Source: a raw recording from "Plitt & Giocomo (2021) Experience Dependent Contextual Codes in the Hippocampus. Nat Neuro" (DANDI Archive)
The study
The authors image hippocampal CA1 while head-fixed mice run virtual-reality linear tracks whose appearance is blended between two extremes (morph 0 and 1), asking how prior experience affects the representation of position and context. 'Rare morph' mice trained largely on the extremes; 'frequent morph' mice saw all morphs equally often.

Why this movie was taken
It is one of many sessions; nobody chose it for its content. Awake female frequent-morph mouse F5 (CaMKII-cre), running for rewards. Two-photon imaging of the CA1 pyramidal cell layer through an implanted cannula; excitatory neurons express GCaMP6f (brighter as calcium rises). Left: fluorescence. Right: same field, rise above each pixel's median in this clip divided by local noise; active cells are bright spots, fine speckle is noise. 140 frames, 0-44.95 s, about 0.32 s apart; each averages 5 raw frames, aligned and smoothed over neighbouring frames, so brief events are blurred. Scale not recorded. Laps: 105 (morph 1) to 1.3 s; 106 (0.5) 2.8-12.3 s; 107 (0) 13.8-23.1 s; 108 (0.25) 24.7-35.0 s; 109 (1) from 36.6 s. Rewards: 8.0, 19.1, 30.7, 42.9 s. Licking: 5.5-9.2, 16.6-20.5, 28.0-32.3, 40.2-44.1 s.

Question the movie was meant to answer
Which cells are active, when, and does their activity relate to track position, track appearance, running or reward?

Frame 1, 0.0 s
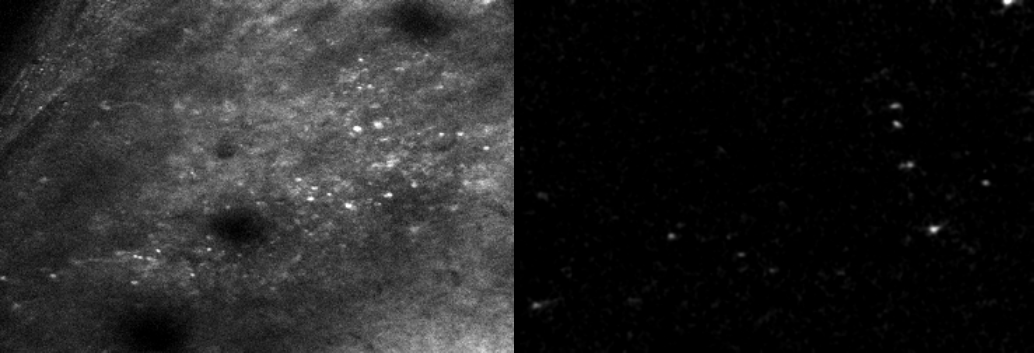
CA1 pyramidal neurons, packed in a thin layer, take input from CA3 and entorhinal cortex onto their dendrites, while local inhibition keeps most of them silent at any moment. In running rodents, many act as place cells, firing in a burst over one stretch of track. Each burst opens voltage-gated calcium channels, and GCaMP6f brightens as it binds the calcium, then fades over several hundred milliseconds, so the signal trails the spikes. The experiment asks whether the same cells fire at matching positions when the track's appearance is blended, or whether the population remaps, and how running and reward contribute.

The mouse is now finishing lap 105 (morph 1), with no licking recorded, and the code is sparse: only about ten cells stand clearly above their own median, scattered through the layer rather than clustered. The strongest cells include one with a faint extension, possibly a proximal dendrite. Many spots that are bright in raw fluorescence are dark in the activity map, so they probably carry steadily high indicator or resting calcium rather than current firing. The dark, rounded gaps are probably blood vessels, and the streaks at one corner are probably fibres. These active cells may be end-of-track place cells, but one moment cannot separate position from context or running.

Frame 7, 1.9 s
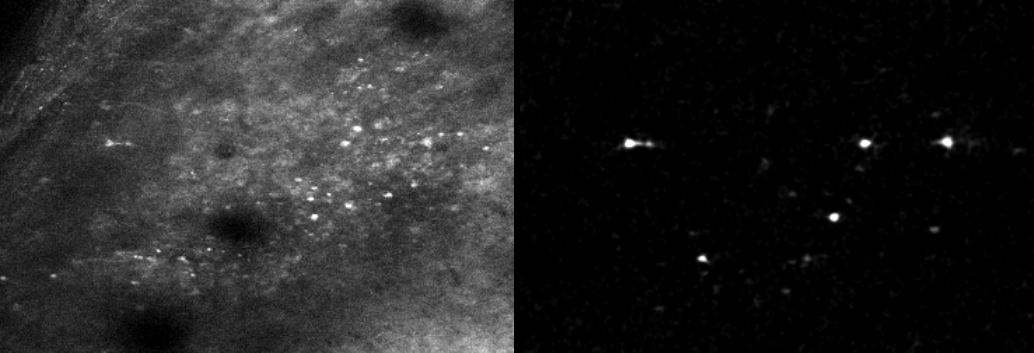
CA1 hands activity from one small set of neurons to another as lap 105 ends, with almost no overlap between the two. Two of the cells active at the start strengthen around 0.6-1.0 s, as expected if spikes are still adding calcium. One then falls away by 1.6 s, while the one with the faint extension outlasts it and is nearly dark now. Their timing fits firing fields near the track's end, though one lap cannot show that.

From about 1.3 s, five other cells rise, and by 1.9 s they are the strongest in the field. One, standing apart, also lights up along a short process, probably a dendrite filling with calcium. They are spread across the layer, so neighbouring cells are not recruited together. Their rise falls in the gap between laps, without licking or reward, so they may respond to the track's disappearance or to distance run beyond it. The mouse is running fast (about 70-90 cm/s on average), which makes a replay event unlikely, since replay accompanies rest (PMC8185092).

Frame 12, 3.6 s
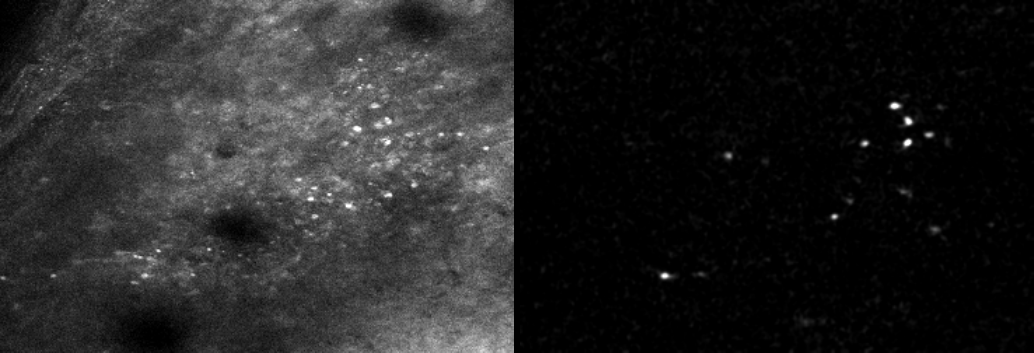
CA1 swaps its active set again as lap 106 (morph 0.5) begins at 2.8 s. The five gap cells fall away at different times: the lowest is faint by 2.6 s, the one with the lit process by 2.9 s and a third by 3.2 s, while two stay strong until about 3.2 s. This staggering, and signals outlasting GCaMP6f's usual decay while the mouse runs on, suggest that some cells kept firing through the gap rather than in one brief event. Two others rise around 2.3 s and fade by 3.6 s; one is crescent-shaped, probably because the indicator fills cytoplasm but not the nucleus.

From 2.9 s, four cells in the densest labelled patch rise, and a cell far across the layer joins by 3.6 s. One of the four is the neuron that fell silent by 1.6 s at the end of lap 105, so it fires on both sides of the gap and under two track appearances. The other three are candidate start-of-track place cells, though track onset could also drive them. Their closeness may be chance, since imaging of nearly a thousand CA1 cells per mouse found no clustering of similar place cells (PMC12933062).

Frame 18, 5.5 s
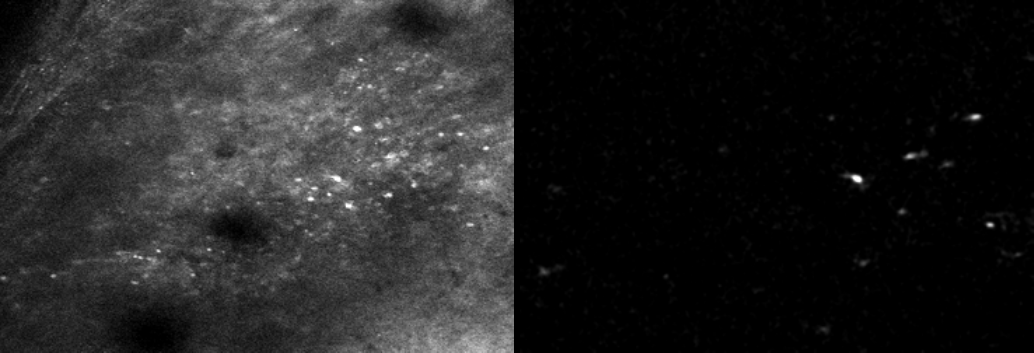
CA1 is now passing activity along the early part of lap 106 in a staggered relay, as expected if place cells fire in turn along the track. The start-of-lap cells in the dense patch fade from about 3.9 s and are nearly gone by 4.5 s, as is the far-off cell that joined them. Another distant cell peaks around 4.2 s and then falls. One cell toward the layer's far edge rises from 3.9 s, and an elongated one beside the fading patch follows from 4.2 s. Both stay strong until about 5.2 s, probably because continued spiking replenishes their calcium, then weaken. That close neighbours peak at different times supports weak anatomical ordering of fields.

A third cell builds from 4.9 s. A fourth appears at 5.2 s and is strongest at 5.5 s, with signal along a short process, probably a dendrite. Its rise coincides roughly with the first licks, well before reward at 8.0 s, so position, anticipation and licking remain entangled; elapsed time or running speed could also shape the sequence.

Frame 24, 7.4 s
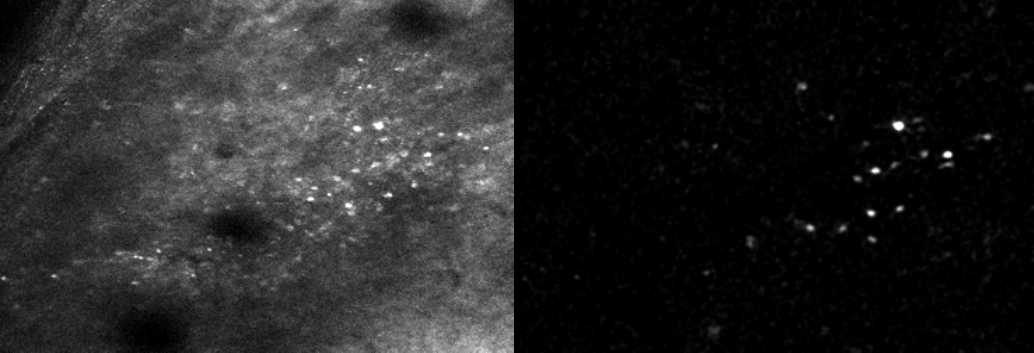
CA1 recruits more neurons as the licking mouse nears reward on lap 106, going from about five clear cells to about ten with overlapping signals. The cell with the lit process stays strong to about 6.1 s, then fades. Its process dims before its soma, probably because thin dendrites clear calcium faster.

Two close neighbours and a third cell in the dense patch rise around 6.1 s and are strongest near 6.5-6.8 s. One neighbour is faint by 7.4 s while the other stays bright, so adjacent cells again differ in timing. Another cell climbs from 6.8 s and now dominates, with a further one just emerging beside the fading cell.

No reward has come yet, so water cannot explain this recruitment. Staggered onsets during continuous licking argue against one shared lick signal and fit successive place fields. In other studies, CA1 fields often crowd near rewards, but slowing or anticipation could also contribute here.

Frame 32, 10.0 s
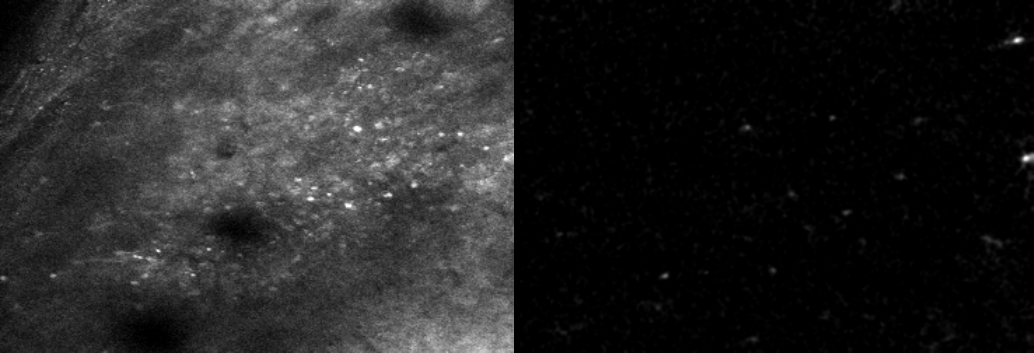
CA1 abruptly quiets around reward on lap 106, then engages a few different neurons. At 7.8 s the pre-reward group is still strong, and a cell outside the dense patch brightens just before water arrives at 8.0 s. By 8.4 s most of the group has dropped sharply, and by 9.1 s very little remains. This fall is more collective than the earlier handovers and fits GCaMP6f decay after many cells stop spiking together. Licking continues to 9.2 s, so licking alone does not sustain them. The mouse slows to about 13 cm/s and covers only some 16 cm between 8 and 10 s, and slow movement lowers place-cell firing in other studies; their fields may also simply end near reward.

Two cells are exceptions. One with a long thin process, probably a dendrite, rises only at about 8.1 s, is lit at 8.4 s and fades by 9.1 s, so it is a candidate reward-related cell, though position remains possible. Another peaks about then and lasts longer, but it is the distant cell that also fired at the start of this lap (about 3.6 s), so it is not reward-specific.

At 10.0 s, after licking stops, two cells at the field's edge brighten with their processes as running resumes (about 64 cm/s over the next 2 s).

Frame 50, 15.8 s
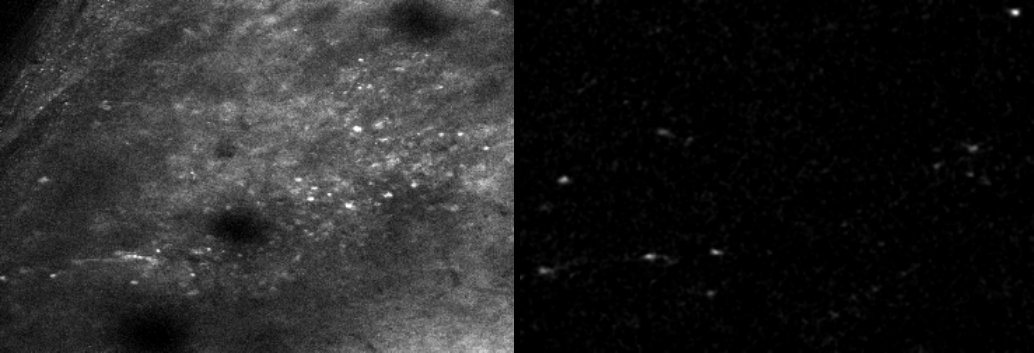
CA1 resumes its sequence after the reward lull, recruiting new neurons as licking has ended and lap 106 runs out. At 11.0 s a cell with several lit processes, probably dendrites, fires strongly but is dim by 12.0 s, as expected after a brief burst. A dense-patch cell and an elongated one stay active to about 12.0 s, then fade by 12.9 s. The mouse is running again, covering roughly 320 to 440 cm between 10 and 12 s, so these successive peaks fit end-of-track place fields.

An isolated cell rises by 12.0 s, dominates the gap with a lit process, and remains visible at 15.8 s. It is probably spiking repeatedly across the lap boundary. It is not the isolated cell that marked the previous gap, which stays dark here, so two successive gaps recruit different neurons.

At 13.9 s, just as lap 107 (morph 0) starts, another cell is already strong, so its spikes probably began before the track appeared. By 15.8 s activity has passed to weaker, scattered cells, one lighting a long dendrite-like process. None of lap 106's four start-of-lap cells fires, although the mouse runs at a similar speed (about 75 against 89 cm/s). Remapping or lap-to-lap variability is therefore likelier than running speed.

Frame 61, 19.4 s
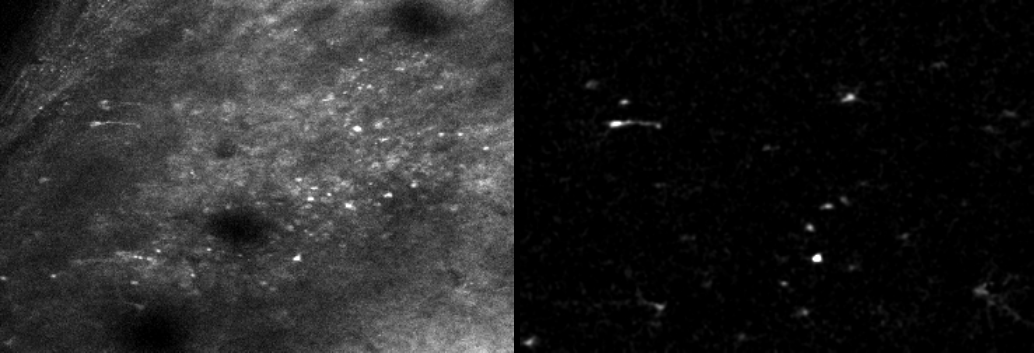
CA1 again relays activity through successive cells as the mouse slows toward reward on lap 107 (morph 0), but the relay is weaker than on lap 106 and uses other neurons. Two of the strongest pre-reward cells of lap 106, which fired at about 235-300 cm, stay silent over the same stretch despite similar licking and slowing. That points to track appearance or lap-to-lap variability rather than to licking or slowing.

Three neighbours in the labelled layer, already faint at 15.8 s, brighten by 16.5 s, so their activity began before licking at 16.6 s. The brightest drops by 17.1 s while one neighbour outlasts it, whereas a rounder cell holds steady to about 18.1 s, probably through continued spiking. A cell with a long process, probably a dendrite, climbs from 17.1 s and peaks near 18.1 s. Another surges by 18.8 s, before reward at 19.1 s, so water did not start it.

Activity rises across reward itself, from about four clear cells at 19.1 s to eleven at 19.4 s. The strongest newcomer, with a long process parallel to the fading cell's, is the neuron that lit just after reward on lap 106. It begins within about 0.3 s of water on both laps, under morphs 0.5 and 0, which makes it the best reward-related candidate so far. The two rewards came only 11 cm apart, so position remains possible.

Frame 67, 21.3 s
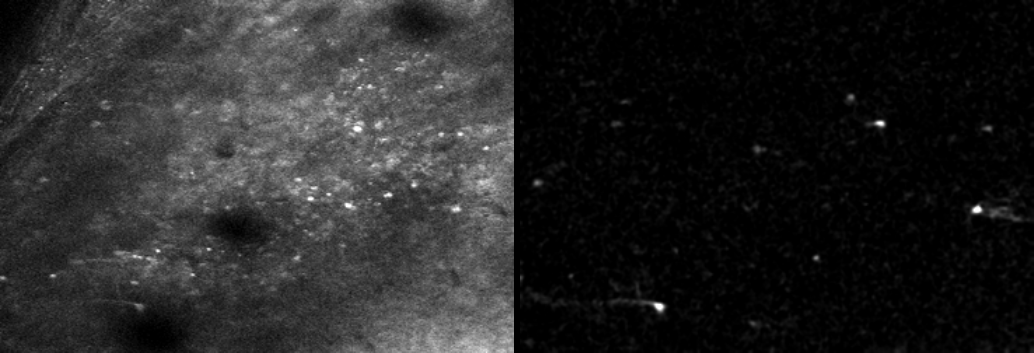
CA1 loses its brief reward-time activity on lap 107, then recruits a new set of neurons about when licking stops. The cell with the long process and the pre-reward surge cell are still strong at 19.7 s, but both weaken by 20.0 s, along with several fainter cells. Licking continues to 20.5 s, so it again does not by itself sustain this activity. Unlike on lap 106, the population does not fall below its level before reward; it returns to it, with about seven clear cells at 20.0 s. The surge cell brightens again at 20.7 s and lingers to about 21.0 s, so it probably spiked anew.

One cell flares at 20.4 s and is faint by 21.0 s, consistent with a short burst. Around 20.7 s another rises with a short process, then by 21.3 s an edge cell with several lit processes and a cell with a long one, weakly active until now, dominate. This comes about 2 s after reward, as did the edge cells' brightening on lap 106, and again as the mouse speeds up (12 to about 57 cm/s). The edge cells are different neurons on the two laps, however, so what recurs is the timing of recruitment rather than a shared set of cells.

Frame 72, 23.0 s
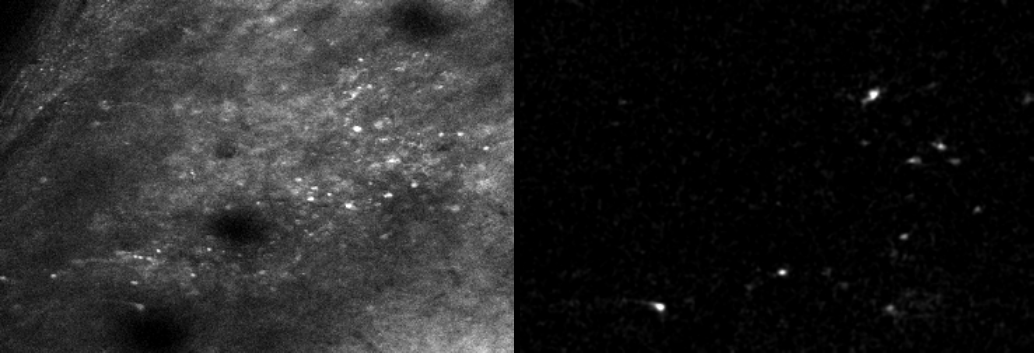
CA1 hands over from the post-reward cells to a late-lap group as the mouse nears the end of lap 107. By 22.0 s only two neurons dominate, the edge cell and the long-process cell, while the short-process cell recruited around 20.7 s has faded. Both survivors outlast GCaMP6f's usual decay, so they probably keep spiking. The edge cell's processes fade by 22.3 s while its soma stays bright, then the soma drops by 22.6 s and is weak at 23.0 s. The long-process cell does the same: at 22.6 s its soma keeps about 80% of its peak rise and its process about half. The process therefore truly declines sooner rather than only sinking into noise, probably because thin dendrites clear calcium faster.

From 22.3 s new cells join one after another, including an elongated cell that strengthens sharply from 22.6 s. With licking over and the track present until 23.1 s, neither licks nor the track's disappearance started these first ones, which fit end-of-track place fields. A cluster of three in the dense patch emerges only at 23.0 s, too close to the track's end to separate position from its disappearance. Running speed, about 82 cm/s here, could contribute.

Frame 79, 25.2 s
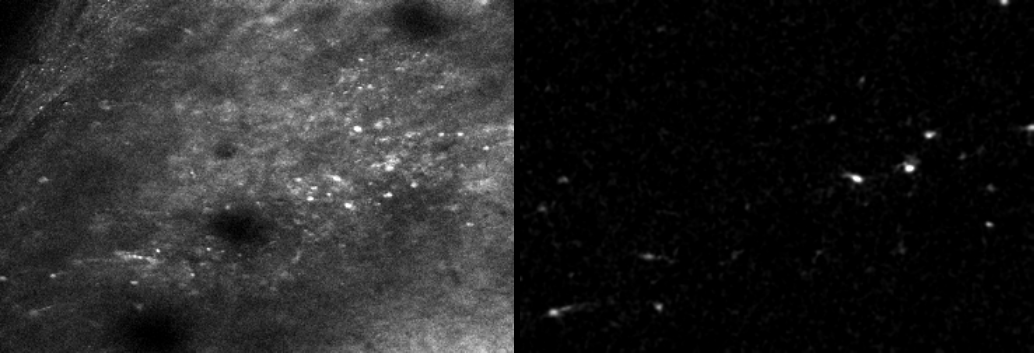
CA1 carries activity across the gap between laps, then recruits a new group as lap 108 (morph 0.25) begins at 24.7 s. Two dense-patch cells of the late-lap cluster, only faint at 23.0 s, surge with lit processes by 23.3 s, just after the track ends, while their third neighbour stays weak. One fades by 24.3 s; the other stays strong, then is dim by 24.6 s. Frame smoothing blurs whether they began before the track ended, so its disappearance remains a possible trigger.

An isolated cell is strong by 24.6 s, just before onset, and faint by 25.2 s, fitting a brief burst. The same neuron fired well into lap 106, so it is not a dedicated gap cell. A distant cell with a long process, probably a dendrite, builds across onset, and by 25.2 s three dense-patch cells brighten, one immediately beside the fading gap cell. Only one of these three belonged to lap 106's start group. A second is the cell with the lit process that fired later on lap 106, at about 5.5-7 s. The resemblance between the two lap starts is thus partial, and running could contribute.

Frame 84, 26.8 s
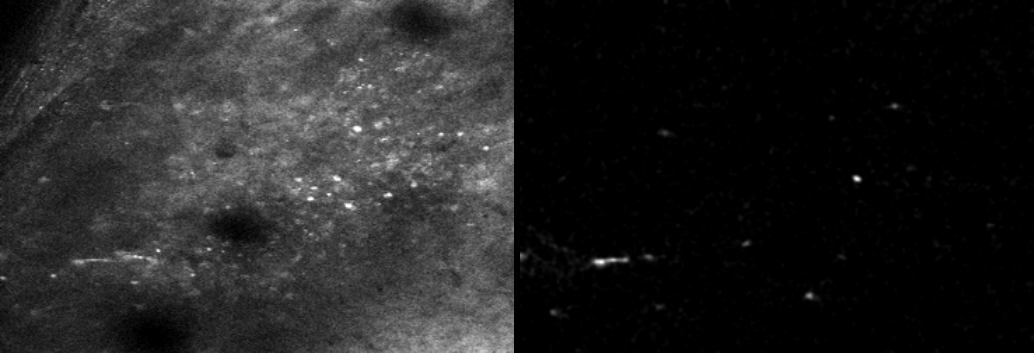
CA1 completes a start-of-lap burst on lap 108 (morph 0.25), then shrinks to a few active neurons. The three dense-patch cells strengthen by 25.5 s, and a fourth, immediately beside one of them, is clear by 25.9 s. Three of the four are dim by 26.2 s and nearly gone by 26.5 s, about 1.8 s after onset. Only one of the four fired in lap 106's start group. Two others also fired on lap 106 but later, at roughly 110-190 cm and 170-280 cm, whereas here both fire at about 50-150 cm. None of these three shared cells fired early on lap 107 (morph 0). CA1 therefore reuses some cells on morphs 0.5 and 0.25 while shifting where two of them fire, as partial remapping or variable fields would.

The strongest cell lights several fine processes at 25.5 s, probably dendrites. They fade by 26.2 s while its soma stays bright, and the soma weakens only by 26.8 s, suggesting a wider field or prolonged spiking.

Across the layer, a long process brightens from 26.5 s and is strong by 26.8 s, with faint branching signal nearby. This is probably a dendrite filling with calcium, since the field as a whole does not shift sideways. Another cell emerges alongside. Licking has not begun.

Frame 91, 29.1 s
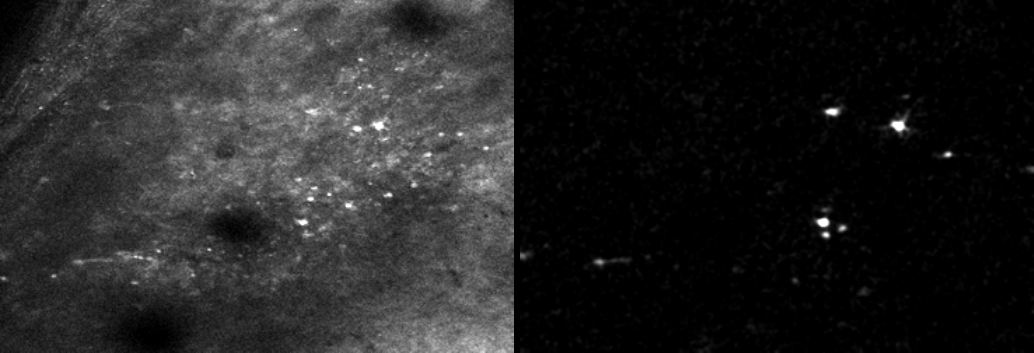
CA1 falls nearly silent in mid-lap 108, then recruits a new group as the slowing mouse starts licking for the coming reward. The last start-of-lap soma and the other weak cells fade by 27.5-27.8 s, leaving mainly the long process. That process dims slowly through 29.1 s, far longer than GCaMP6f decay after one burst, so it probably received repeated calcium entry, though a slow focal shift remains possible.

By 28.5 s one dense-patch cell is strong, having been barely detectable at 27.8 s, so its rise straddles the first licks at 28.0 s. Two immediate neighbours strengthen more gradually to 29.1 s. Farther away, one cell climbs from faint at 28.5 s to very bright with radiating processes, probably proximal dendrites filling during a strong burst; an elongated cell builds alongside it, and another joins only at 29.1 s.

The bursting cell and the late joiner are the two that fired strongly before reward on lap 106. Each starts within about 30 cm of its position there, around 235-265 cm, yet both were silent on lap 107 (morph 0), when the mouse licked and slowed similarly. Licking, slowing or anticipation alone therefore cannot explain them; a place field expressed on some track appearances, or on some laps only, fits better. Reward is still 1.6 s away.

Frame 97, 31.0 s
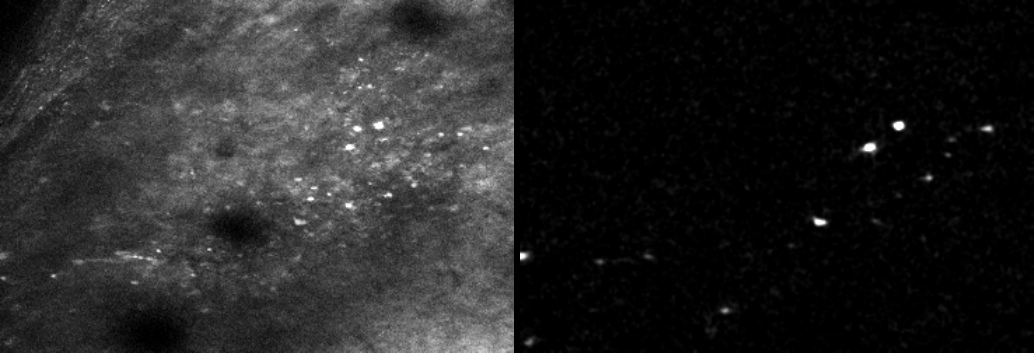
CA1 passes its pre-reward activity through successive neurons as the mouse licks up to reward on lap 108. In the dense patch, the side neighbour fades by 29.8 s and the lower one by 30.4 s, while the upper one, strengthening at 29.4 s, is gone by 31.0 s. The patch's strongest signal persists but flattens and drifts slightly while other cells stay put, so an overlapping neighbour may have taken over. The elongated cell is nearly dark by 30.4 s. The strongly bursting cell loses its radiating processes by 31.0 s but keeps a bright soma, repeating the earlier dendrite-before-soma fading.

Meanwhile a cell at the field's edge is strong by 30.1 s and another across the layer by 30.4 s. A neighbour of the bursting cell emerges at 30.4 s and surges across reward at 30.7 s. Water did not start these rises; place or anticipation could. A distant cell appearing only at 31.0 s is a tentative reward-related candidate. It is too soon to judge post-reward quieting.

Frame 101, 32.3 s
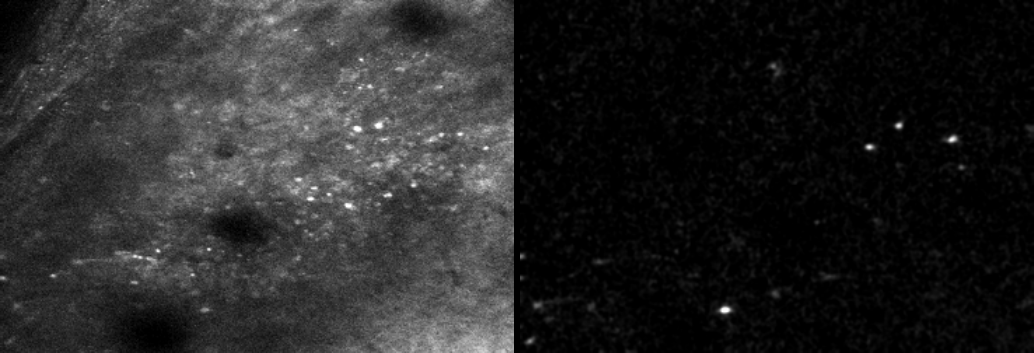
CA1 quiets after reward on lap 108 too, and begins recruiting different neurons as licking ends. Several weaker cells fade by 31.7 s, and one bright cell drops sharply over the same period, as expected once spiking stops and GCaMP6f releases its calcium. Licking continues to 32.3 s, so again it does not by itself sustain the pre-reward group. Two neighbours fade more slowly and remain visible at 32.3 s; they may still spike occasionally, though their very strong signals would also take longer to decay from view. The mouse has slowed to about 10 cm/s without clearly stopping, so slow movement or fields ending near reward remain possible causes.

A distant cell, weakly active at 31.0 s, nearly disappears by 31.7 s, then returns at 32.0 s and dominates by 32.3 s. Another surges at 32.3 s from a faint signal. Both surges come about 1.5 s after reward, as the mouse speeds up again (about 54 cm/s over the next 2 s), which fits post-reward position or resumed running better than an immediate water response.

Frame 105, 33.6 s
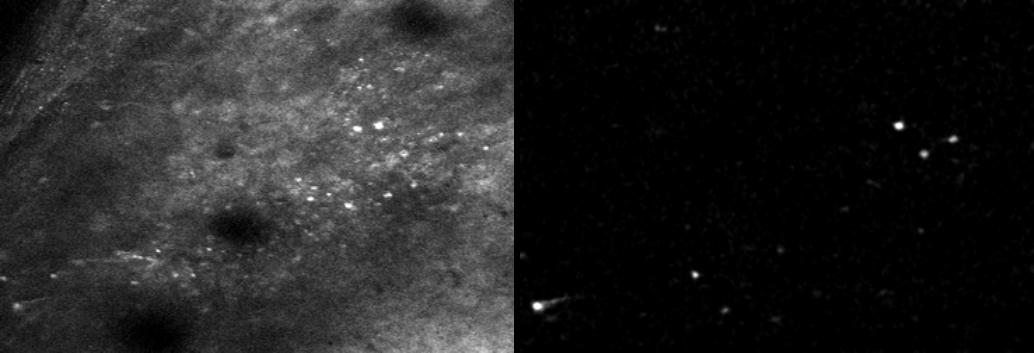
CA1 replaces its first post-reward cells with a staggered late-lap set, all after licking stopped at 32.3 s. The distant cell that dominated at 32.3 s stays strong to about 33.0 s, then drops and is nearly gone by 33.6 s, as expected once a burst ends. The other surging cell peaks around 32.7-33.0 s and then weakens. A third cell appears at 32.7 s, peaks near 33.0-33.3 s and is already declining.

An edge cell, faint at 32.3 s, climbs steadily and fills a tapering process, probably a dendrite, by 33.0 s. It is not one of the edge cells that brightened after reward on laps 106 and 107, so each lap has used different neurons at this delay. It does match a weak signal at the end of lap 105 (morph 1), at a similar late stretch of track, which tentatively suggests a late-track field.

Of two dense-patch cells, one fades by 33.3 s while the other, already active before reward, strengthens again, so it must be spiking anew. Another emerges between them by 33.6 s. This last neuron fired before reward on lap 106, at about 220-280 cm rather than near 390 cm, so it does not keep one field across these laps.

